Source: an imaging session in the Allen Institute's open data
# After the picture has gone: two volleys of activity in the upper layers of visual cortex

The most active neuron in this patch of mouse primary visual cortex does almost nothing while its favourite picture is on the screen. It fires when the picture disappears. It does so on 98% of repeated showings, and it alone produces 29% of the calcium activity of 245 excitatory cells during an hour of work.

This cell is the extreme member of a group. Each flash of a familiar picture set off two volleys, in largely different cells: one when the picture came and one when it went. Both identified the picture, but only the first clearly signalled that it had changed. Over the hour the first volley faded while the second held or grew. Most of the other cells stayed nearly silent until a film came on.

## The circuit and the task

Excitatory cells in layer 2/3 of primary visual cortex receive input from layer 4, the thalamus, each other and higher areas. They pass the result to deeper layers and to the rest of the visual cortex. Local inhibitory cells and the animal's state set how strongly they respond.

The cells described here lay 175 µm deep, in a field of about 350 by 400 µm, in a 106-day-old male mouse. They made the calcium indicator GCaMP6f and were imaged 31 times a second. Response times below are corrected for the indicator's slow decay. The glow of the surrounding axons and dendrites, called neuropil, has been subtracted.

The mouse watched a natural picture flash for 250 ms, with 500 ms of grey between flashes. The picture repeated until it was swapped for another from a set of eight, and a lick just after the swap earned water. Licking too early postponed the swap. Occasionally a flash was omitted. The mouse knew these pictures from eight earlier sessions and had met omissions in one. After the task came five minutes of grey and ten showings of a 30-second film.

This mouse was a runner, moving for 82% of the task. For about 50 minutes it caught 121 of 151 changes (80%). It licked to 14% of ordinary repeats, or 21% once it had waited three seconds, as it nearly always had before a change. Then it quit, catching only 3 of the last 47, although it kept running.

## One set of cells for the picture, another for the gap

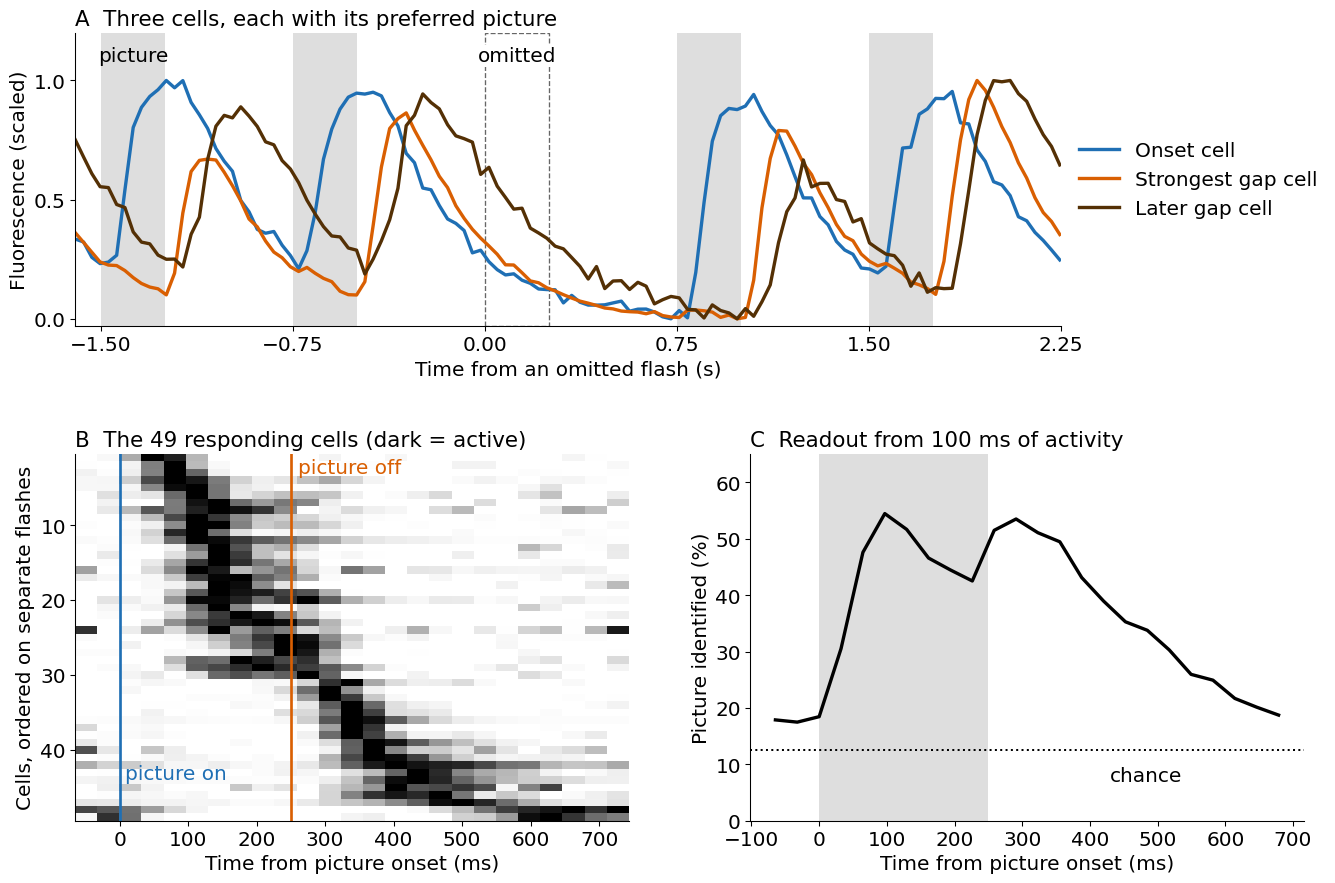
Only 49 of the 245 cells (20%) responded reliably to repeated pictures, against at most one when the flash times were scrambled. They were selective: 34 responded to just one of the eight.

Thirty were onset cells, driven by the picture's arrival, with activity peaking at a median of 145 ms. The other 19 were gap cells. They peaked between 310 and 630 ms, at a median of 370 ms, or 120 ms after the screen had returned to grey. Only seven cells joined both volleys. Peak times form a continuous sequence, so the border between the groups is a convenience, but each cell kept its place in that sequence on separate sets of flashes (correlation 0.97).

The second volley was nearly as informative as the first. On held-out flashes, activity during the picture identified it 70% of the time, and activity in the following quarter second did so 62% of the time (chance is 12.5%). Without the strongest gap cell the figure was still 61%. The late pattern was largely a new one. A readout trained on the first volley scored 25% in the middle of the gap, where one trained on the gap scored 50%.

Gap cells were not reporting licks, since they responded fully when the mouse ran straight through a flash. Nor were they keeping time with the rhythm: they did not fire for a flash that was omitted. Only three of the 245 cells were more active during an omission than during an ordinary flash, and weakly so. That fits earlier work on this task, which found the prominent omission signal in VIP inhibitory cells (Garrett and colleagues, 2020).

The second volley looks more like an echo than a stored memory. Readout from 100 ms of activity fell from 54% just after the picture ended to about 18% before the next flash. The volley was also uneven, with 15 of the 19 gap cells preferring one of just two pictures.

The simplest mechanism is that removing a picture is itself a stimulus. Where a dark patch returns to grey, the screen brightens, and a cell tuned to that local contrast will fire. This would explain the selectivity and the earliest gap cells. The latest ones, nearly 400 ms behind the picture's end, may need a rebound from inhibition or recurrent excitation, which has been proposed for offset responses in auditory cortex (Bondanelli and colleagues, 2021). Nothing here tests these ideas.

## The first volley carries the news

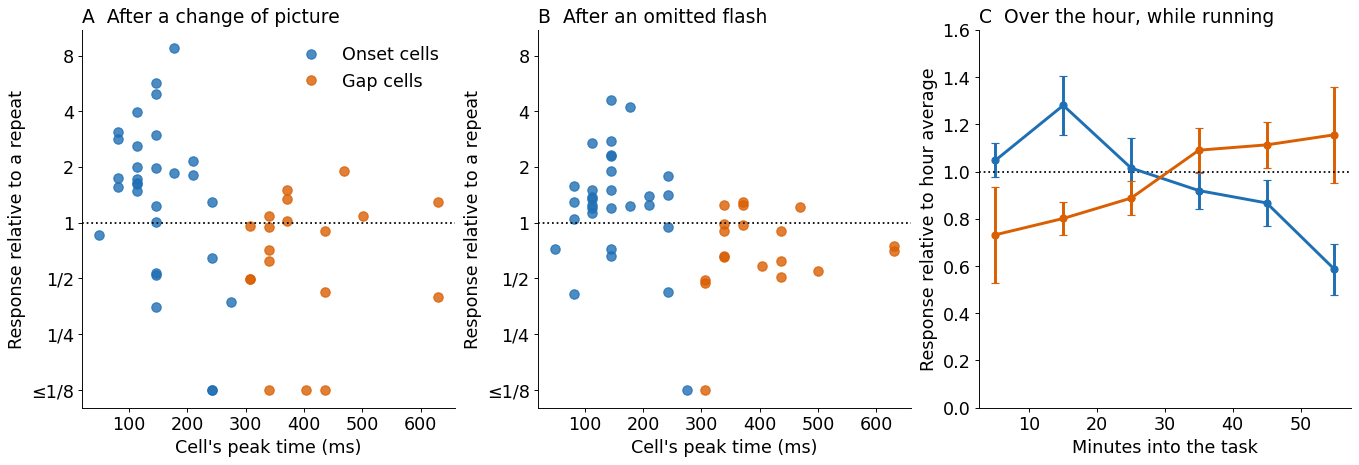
Onset cells responded a median 1.7 times as strongly to a newly changed picture as to the same picture after several repeats. The most extreme responded almost nine times as strongly. Gap cells showed no such boost, with a ratio of 0.9 (panel A). About 15 further cells, which ignored repeats, also joined the first volley after a change.

A pause did part of what a change did. After an omitted flash the same picture drove onset cells 1.3 times as hard as usual, while gap cells fell to 0.7 (panel B). Cells boosted most by a change were also boosted most by a pause (correlation 0.65). Part of the change signal may therefore need no comparison between pictures: a pathway that has rested could simply answer more strongly.

Depressing synapses behave this way, and a model built from them reproduces both neural responses and mouse errors in this task (Hu and colleagues, 2021). In auditory cortex, too, offset responses depress less than onset responses (Olsen and Hasenstaub, 2022). Alternatively, VIP cells active during the pause could release the next response from inhibition.

Behaviour complicates the contrast. The mouse brakes when it sees a change, just as the second volley is due, and slowing weakens responses. With speed, licking and elapsed time taken into account, a change still added 55% to onset responses and 1% to gap responses. Compared with false licks on which the mouse braked about as hard, caught changes gave ratios of 1.9 and 0.8. But on the 70 changes that the mouse ran through, many of them late in the session, the groups did not clearly differ.

Braking also blurs the omission result, since the mouse often licked at the next flash. With the mouse running and not licking, the ratios were about 1.2 for onset cells and 0.8 for gap cells, a difference that was dependable only among the stronger responders. Gap cells seem to gain nothing from a rest. Whether repetition actually strengthens them is uncertain.

## Over the hour, the balance shifts to the second volley

The two groups also parted on a much slower scale (panel C above). From the first half hour to the second, on flashes when the mouse was running and not licking, onset responses fell to a median 0.69 of their earlier size. Gap responses rose to 1.48. Twenty-one of 30 onset cells weakened and 14 of 19 gap cells strengthened (p = 0.001 for the difference).

The fading is the surer half of this shift. The mouse ran about 10% faster in the second half hour. Allowing for that left the onset decline intact, but reduced the gap cells' ratio to between 1.1 and 1.2, too little to be sure of a rise.

Bleaching does not explain different trends in intermingled cells, and resting brightness changed by only about 2% in both groups. Nor does picture preference: gap cells gained on onset cells for all five pictures that had both kinds. The tissue did slide about 10 µm sideways, and the trend varied weakly with position in the field, so a small drift of focus may contribute.

The mouse changed as well. It drank 0.87 ml, and its pupil area grew by 78% between the first and last ten minutes. Habituation, satiety, arousal and the amount of light reaching the retina cannot be separated here.

Other work shows that layer 2/3 cells can either weaken or strengthen during a sustained stimulus, depending on their input from parvalbumin and somatostatin inhibitory cells (Heintz and colleagues, 2022). My guess is that a similar balance shifts here across thousands of flashes, and that a weaker first volley leaves less inhibition in the way of the second.

## Six cells supply half the activity

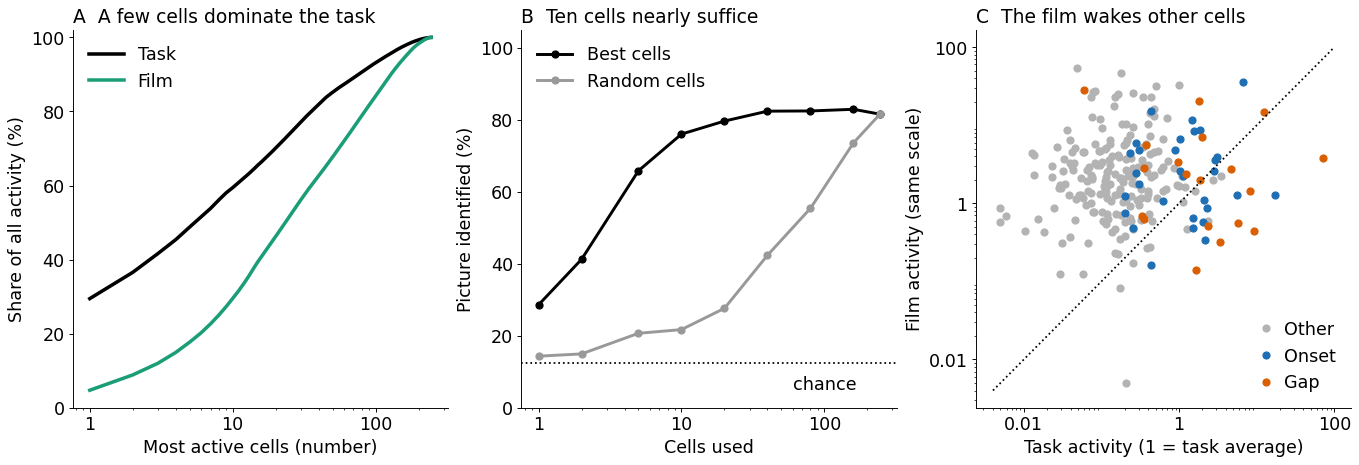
The typical cell produced one detectable calcium event every two and a half minutes of the task. Six cells, four of them gap cells, supplied half of all activity (panel A). That measure weights large bursts heavily. If every event counts equally, the leading cell's share falls to 9%, and half the total takes 17 cells.

The leaders were very dependable. The strongest gap cell reached nearly three times its resting brightness after its preferred picture. The strongest onset cell answered all 460 repeats of its own. The median responding cell, by contrast, rose clearly above its background on only about a quarter of its preferred flashes.

Information was just as concentrated (panel B). Using both volleys, the whole population identified the picture on 82% of held-out flashes. The best five cells reached 66% and the best ten 76%. Ten random cells managed 22%, and it took about 160 random cells to approach the best ten. Without its best 40 cells, the population fell to 31%.

For these pictures, a downstream neuron would thus gain far more from choosing its inputs than from pooling many. The probable cause is a high firing threshold combined with narrow tuning, so that eight pictures happen to suit only a few cells well. Calcium imaging misses many isolated spikes, which exaggerates the inequality.

## A film wakes the silent majority

Most of the quiet cells could be driven by vision. During the film, mean activity rose 4.6-fold and the median cell went from 0.4 to 3.8 events a minute. At least 170 cells (69%) fired at repeatable moments of the film. A more sensitive measure, based on fluorescence, found 231, compared with about 55 in an equally long sample of the task.

The film also changed which cells led (panel C above). A cell's activity in the task said nothing about its activity in the film (rank correlation 0.04). The six cells that supplied half the task activity supplied 5% of the film activity. Their dominance belonged to the match between cell and stimulus, and was not a fixed excitability.

The pupil had nearly twice its usual task area during the film, but arousal is unlikely to be the main explanation. The increase remained more than fourfold at similar running speeds, and against the few minutes of the task when the pupil was widest. It was still there on the tenth showing. Most probably the film's motion and variety meet the preferences of many more cells. Familiar pictures are also known to drive this layer less than new ones (Garrett and colleagues, 2020), but this session cannot separate familiarity from content.

## Cells fluctuate together in small, scattered groups

Across repeats of one picture, the cells varied almost independently. The mean correlation between pairs was 0.005, or 0.04 with lighter removal of the neuropil. Because neuropil itself reflects shared input, the true value may lie between the two.

A few pairs stood out. After allowing for running, pupil, gaze, brain motion and slow drift, correlations above 0.2 occurred in 10 of 167 pairs that preferred the same picture. They occurred in only 7 of 1,986 pairs of responding cells with different preferences, although such pairs are seldom active together, which makes coupling harder to see.

The clearest group was three onset cells that preferred one picture and all responded at least three times as strongly when it first appeared. They rose and fell together with correlations of 0.26 to 0.43. They lay 95 to 250 µm apart, too far for light from one to contaminate another. Shared input, or the selective connections known to link similarly tuned cells, could bind such a group. Yet a shared preference was usually not enough: the average correlation among like-tuned pairs was only 0.03.

## Responses collapse while the mouse collects its reward

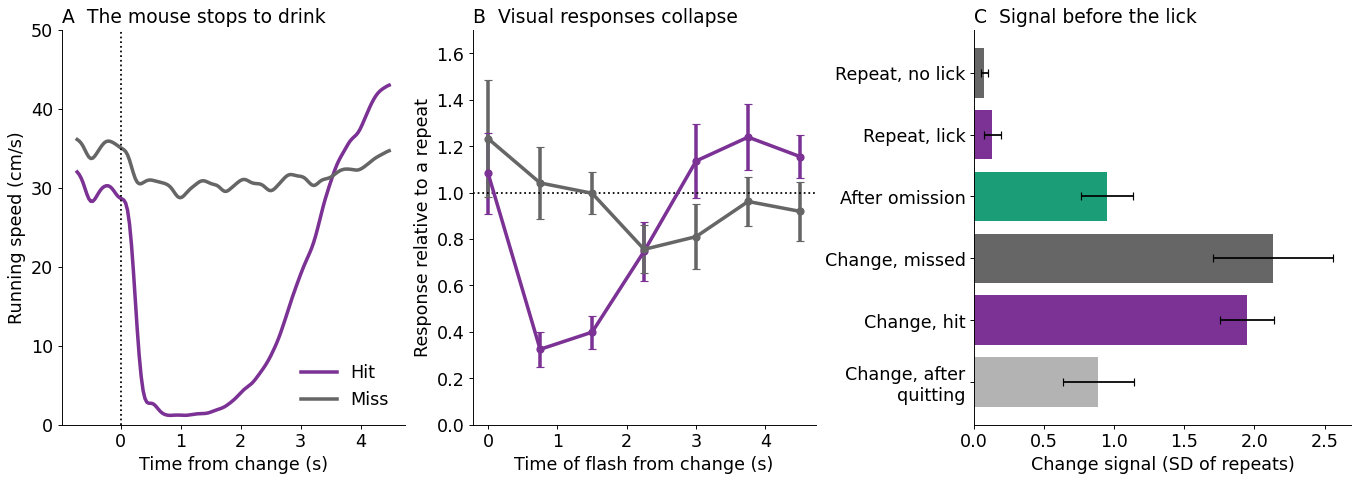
On a hit, the mouse went from about 30 cm/s to a near standstill within half a second, drank, and was back to speed by about three and a half seconds (panel A). During the two flashes after a rewarded change, responses fell to a median 36% of their usual size, and 44 of the 49 cells were weakened (panel B). Readout of the picture dropped from 82% to 41%.

This could be mistaken for adaptation to the new picture. But after missed changes, most of them late in the session, the mouse kept running and the same two flashes drew full responses (102%). Responses after hits also recovered as running resumed, while the picture was still repeating.

Stopping accounts for much of the collapse. Repeats seen while nearly still drew half the response of those seen at a run, in both groups, and slowing without any licking had a similar effect. The effect is fast. When the mouse braked and licked at an unchanged picture, the first volley of that flash was intact (102%) and the second was already down to 62%. Movement of the brain is an unlikely cause, since the cells' raw brightness changed by only about 1% during drinking.

Running is known to raise visual gain in this layer, through neuromodulation and inhibitory circuits whose details are disputed (Pakan and colleagues, 2016). In a mouse that runs by default, each success therefore turns these visual responses down for about two seconds. Onset cells lost somewhat more than speed alone predicted, so drinking or reward may add suppression of its own.

## The change signal precedes the action but does not settle it

The population distinguished a change from a repeat within 130 ms. On hits the mouse began to brake at about 150 ms, its speed had halved by a median of 275 ms, and the first lick came at 430 ms. The start of the first volley is thus just early enough to guide the action. The second arrives when the mouse is already braking.

The early signal was fallible. Given one change and one repeat, fluorescence in the first 190 ms picked the change 76% of the time, or 85% with lighter neuropil removal. Distinct calcium events did better, at about 90%. The best ten cells did about as well as all 245.

While the mouse was working, the fluorescence signal was about as large on its 30 misses as on hits: 2.1 and 1.9 standard deviations above ordinary repeats (panel C above). Distinct events did favour hits, which recruited about five extra cells against three on misses, partly because different pictures were missed. A change could therefore register here and still go unanswered.

The signal was essentially absent before licks at unchanged pictures. Activity in the half second before such a flash barely predicted the lick (55%, with chance at 50%). The wheel did better (69%), because the mouse was already running more slowly.

One picture was especially hard. The mouse caught only 5 of 18 changes to it, against 116 of 133 for the others. It still evoked a change signal in these cells, ranking anywhere from third to last of the eight depending on the measure. In the neuropil, which pools many more neurons, its signal was among the weakest, so a weak cortical response may contribute to those misses.

Two further observations tie the signal to behaviour. The flash after an omission evoked about half a change signal, and the mouse licked at 40% of those flashes, against 14% of ordinary repeats and 10% of the omissions themselves. This is the error expected of an animal that listens for rested synapses, though the broken rhythm alone might prompt it. Also, once the mouse had quit, the change signal was only 0.9. It had already slipped from 2.5 to 1.5 while the mouse was still working, so quitting may be a cause, a consequence or a coincidence.

## What this patch of cortex seems to do

In this one session in one mouse, layer 2/3 of visual cortex described each familiar picture twice, using a small and unequal cast of cells. The first description was larger after a change or a pause, probably because its pathway had rested, which made it a usable but fallible sign of change. The second reported what had just vanished. Running scaled both. The decision to lick probably draws on a much wider population and is completed elsewhere. Whether the gap cells help the mouse to bridge the grey interval, or are only a by-product of seeing a picture end, remains open.

